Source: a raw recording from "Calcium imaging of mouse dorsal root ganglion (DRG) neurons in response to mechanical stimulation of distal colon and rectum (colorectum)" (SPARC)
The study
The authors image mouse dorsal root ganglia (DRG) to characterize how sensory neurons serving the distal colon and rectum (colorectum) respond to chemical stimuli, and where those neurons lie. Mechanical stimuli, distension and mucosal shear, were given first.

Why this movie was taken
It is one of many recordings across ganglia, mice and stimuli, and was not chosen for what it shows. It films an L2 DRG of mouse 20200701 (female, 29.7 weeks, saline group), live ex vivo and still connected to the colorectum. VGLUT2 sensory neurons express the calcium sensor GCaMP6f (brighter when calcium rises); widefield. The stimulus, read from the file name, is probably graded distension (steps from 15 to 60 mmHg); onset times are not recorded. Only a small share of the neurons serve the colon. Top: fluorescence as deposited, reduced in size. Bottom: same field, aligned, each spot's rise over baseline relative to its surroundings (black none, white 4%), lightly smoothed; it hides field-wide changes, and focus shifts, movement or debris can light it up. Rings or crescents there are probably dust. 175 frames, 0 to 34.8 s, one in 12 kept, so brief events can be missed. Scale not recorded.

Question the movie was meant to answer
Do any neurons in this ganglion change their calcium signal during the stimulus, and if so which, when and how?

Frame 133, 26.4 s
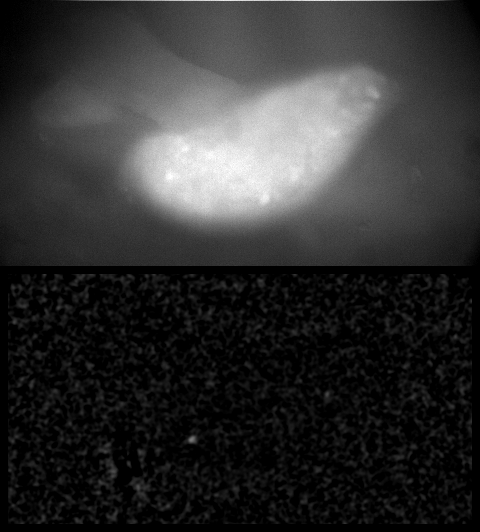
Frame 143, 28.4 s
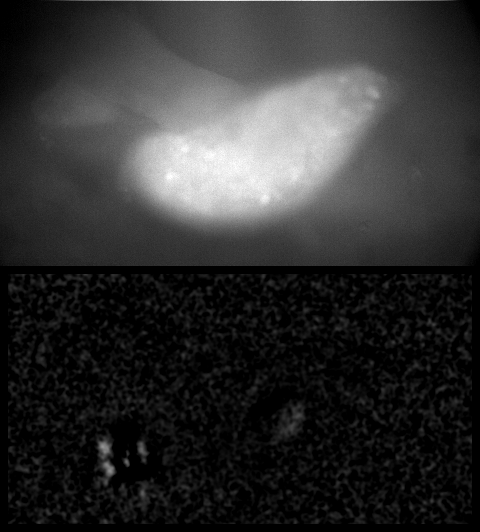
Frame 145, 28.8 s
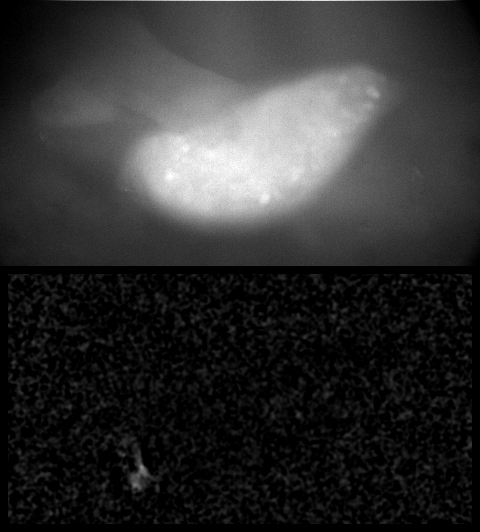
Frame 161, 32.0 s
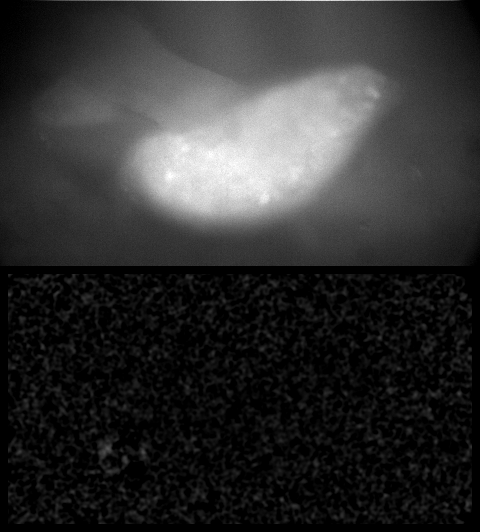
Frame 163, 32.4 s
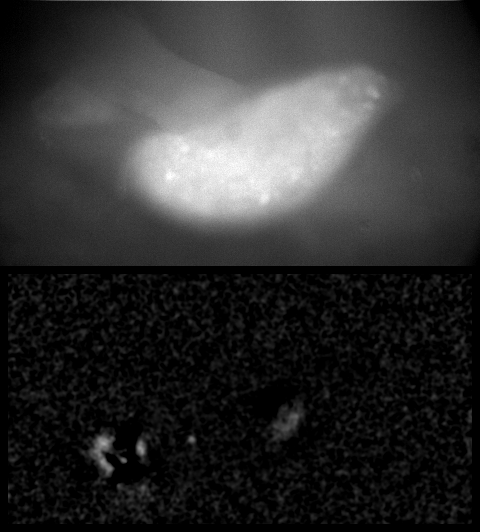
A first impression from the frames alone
One neuron goes from isolated small transients to a train of repeated calcium bursts. The same soma-sized site gives small rises at 1.4 and 18.6 s. It then gives peaks near 26.2, 27.2, 29.4, 30.8, 32.4 and 33.0 s, the later ones up to about 5% above rest. The spot is compact, stays in place, and appears with the tissue still, in the flanking-patch displacement (32.4 s) and in the opposite one (33.0 s), so movement explains it poorly. Spikes invading the soma would produce such fast rises and graded falls. Inference: a pressure step may have crossed the threshold of a colorectal afferent, or a spontaneous firer may have changed mode. Without onset times these cannot be separated.

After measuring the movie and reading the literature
A quiet sensory neuron begins a pulse train
One nerve cell in a mouse spinal ganglion, almost silent for 25 seconds, gave seven calcium pulses in the last 9 seconds of the film, three during what looks like the fourth bowel stretch and four after it, but timing tests do not show that the stretch caused them.

The tests that would link this cell to distension either cannot be run (pressure log, no-pressure trial, repeat, colon label) or did not favour the link. What follows concerns 1 cell in 1 recording.

Seen: at one fixed, soma-sized spot in the blunt half of an L2 ganglion, fluorescence in the deposited panel rises within 0.2-0.4 s and decays with a time constant of 0.6-0.9 s (5 of 5 fitted events). Nine events are detected, seven of them after 25 s, up to 5.6% over a noise of 0.4%. Two small ones (18.6 and 25.8 s) vanish at a stricter threshold. The strictest detector finds five events here and none at 361 control sites. Tissue motion predicts under 1%. The trace does correlate with slow sideways drift (0.58), but the pulses do not follow frame-to-frame movement. The events are in the unprocessed panel, so the display's averaging did not make them; keeping one frame in 12 could hide doublets and clip peaks.

Inferred: spikes. In the group's own work, single action potentials give transients above about 3% that recover in 1-2 s. "Bursts" therefore overstates it: each pulse may be one or a few spikes.

Stimulus timing is inferred too. The ganglion shifts four times for about 5 s, matching the published 5-s steps. A labelled distension movie shows the same pattern, growing in size, and the one shear movie opened does not. Ascending pressure is assumed.

On that clock the cell fires once before any step, then 0, 0, 1 and 3 times in steps 1-4, and four times after the last release, including its two largest pulses. It is not more active within steps (4 of 9 events, 5.1 expected). Circularly shifting the whole train gives as late a cluster 12% of the time. The start, 1.9-2.3 s into the fourth step, has a 6.6% chance, but that step was picked afterwards. Lyr1, the other recording of this ganglion, shows no events at the site, although half-size copies of the trace would have been detected (8 of 9); a different focal plane may still hide the cell.

I therefore favour an irregular spontaneous firer (0.52) over distension-triggered firing (0.36). The cause is untested. No other of five opened movies shows such a train. Sparse single-spike transients (PMC6513768), high-threshold splanchnic afferents and spontaneous ganglion transients are known, so this is one more case of a known kind. A by-product is that tissue motion may recover missing stimulus times: clear steps in 4 of 5 distension movies, counting this one.

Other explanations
1. Triggered by the fourth distension or its aftermath (high-threshold afferent with delay and after-firing, or a provoked contraction): 0.36. For: start 1.9-2.3 s after that onset; 3 events in step 4 against 0, 0, 1 earlier. Against: circular shift 12%, events outlast release by over 4 s, 1 cell and 1 run, pressure order assumed. Untested: contraction, threshold, innervation.
2. Run-down, light or traction excitation: 0.09. For: old mouse, displaced tissue. Against: no events in steps 1-2. Not testable.
3. Movement, focus or dust: 0.03. For: drift correlation 0.58. Against: gradient predicts <1%; 361 control sites with 0 strict events.
4. Graded step-locked pressure coding: counted against by 0, 0, 1, 3 in steps and 4 after.

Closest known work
Nearest: PMC6513768 (opened): GCaMP6f transients in DRG somata match single action potentials, usually >3%, back to baseline in 1-2 s; colorectal afferents give few spikes at threshold. Same: amplitude, kinetics, low count. Left as new: only this cell's late train outlasting the presumed step; not found in the parts read.
PMC7991386 (opened): same method and steps; distension spikes generally >2 Hz, faster than here.
PMC6288476 (passages): high-threshold splanchnic afferents respond to noxious distension; mesenteric ones often adapt rapidly, unlike this cell.
PMC11017743 (passages): spontaneous calcium transients in DRG neurons in vivo; GCaMP6s, L4, inflammation.
PMC3791392 (passages): stretch-evoked calcium transients in colonic afferent endings, not somata.
PMC13254814 (word search only, no match).

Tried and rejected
Saturation, duplicates, bleaching, motion. Processing: the lower panel's alignment, baseline and smoothing could not have made the events, since they are in the top panel; reduction in size blurs space only. Keeping 1 frame in 12 (0.2 s) can miss or clip brief events and hide doublets, so counts and peak sizes are lower bounds; it cannot create decays spanning 4-6 frames. The late cluster could be an effect of the 35-s excerpt.
Binomial enrichment p=0.002: withdrawn.
Lyr1 and Lyr2 as simultaneous planes: y motion agrees at a 2.2 s lag (r=0.98), but the x path differs at step 4 and the moving debris patch does not correlate; probably separate runs, unresolved.
Other sites as support: Lyr1 cell (271,185) rises slowly around step 4 but correlates 0.59 with x motion; Lyr2 site B changes slowly, is highest in steps 2 and 4, and correlates 0.46 with y motion; site C shows no step pattern. None counted. S1 traces follow large motion; not used.

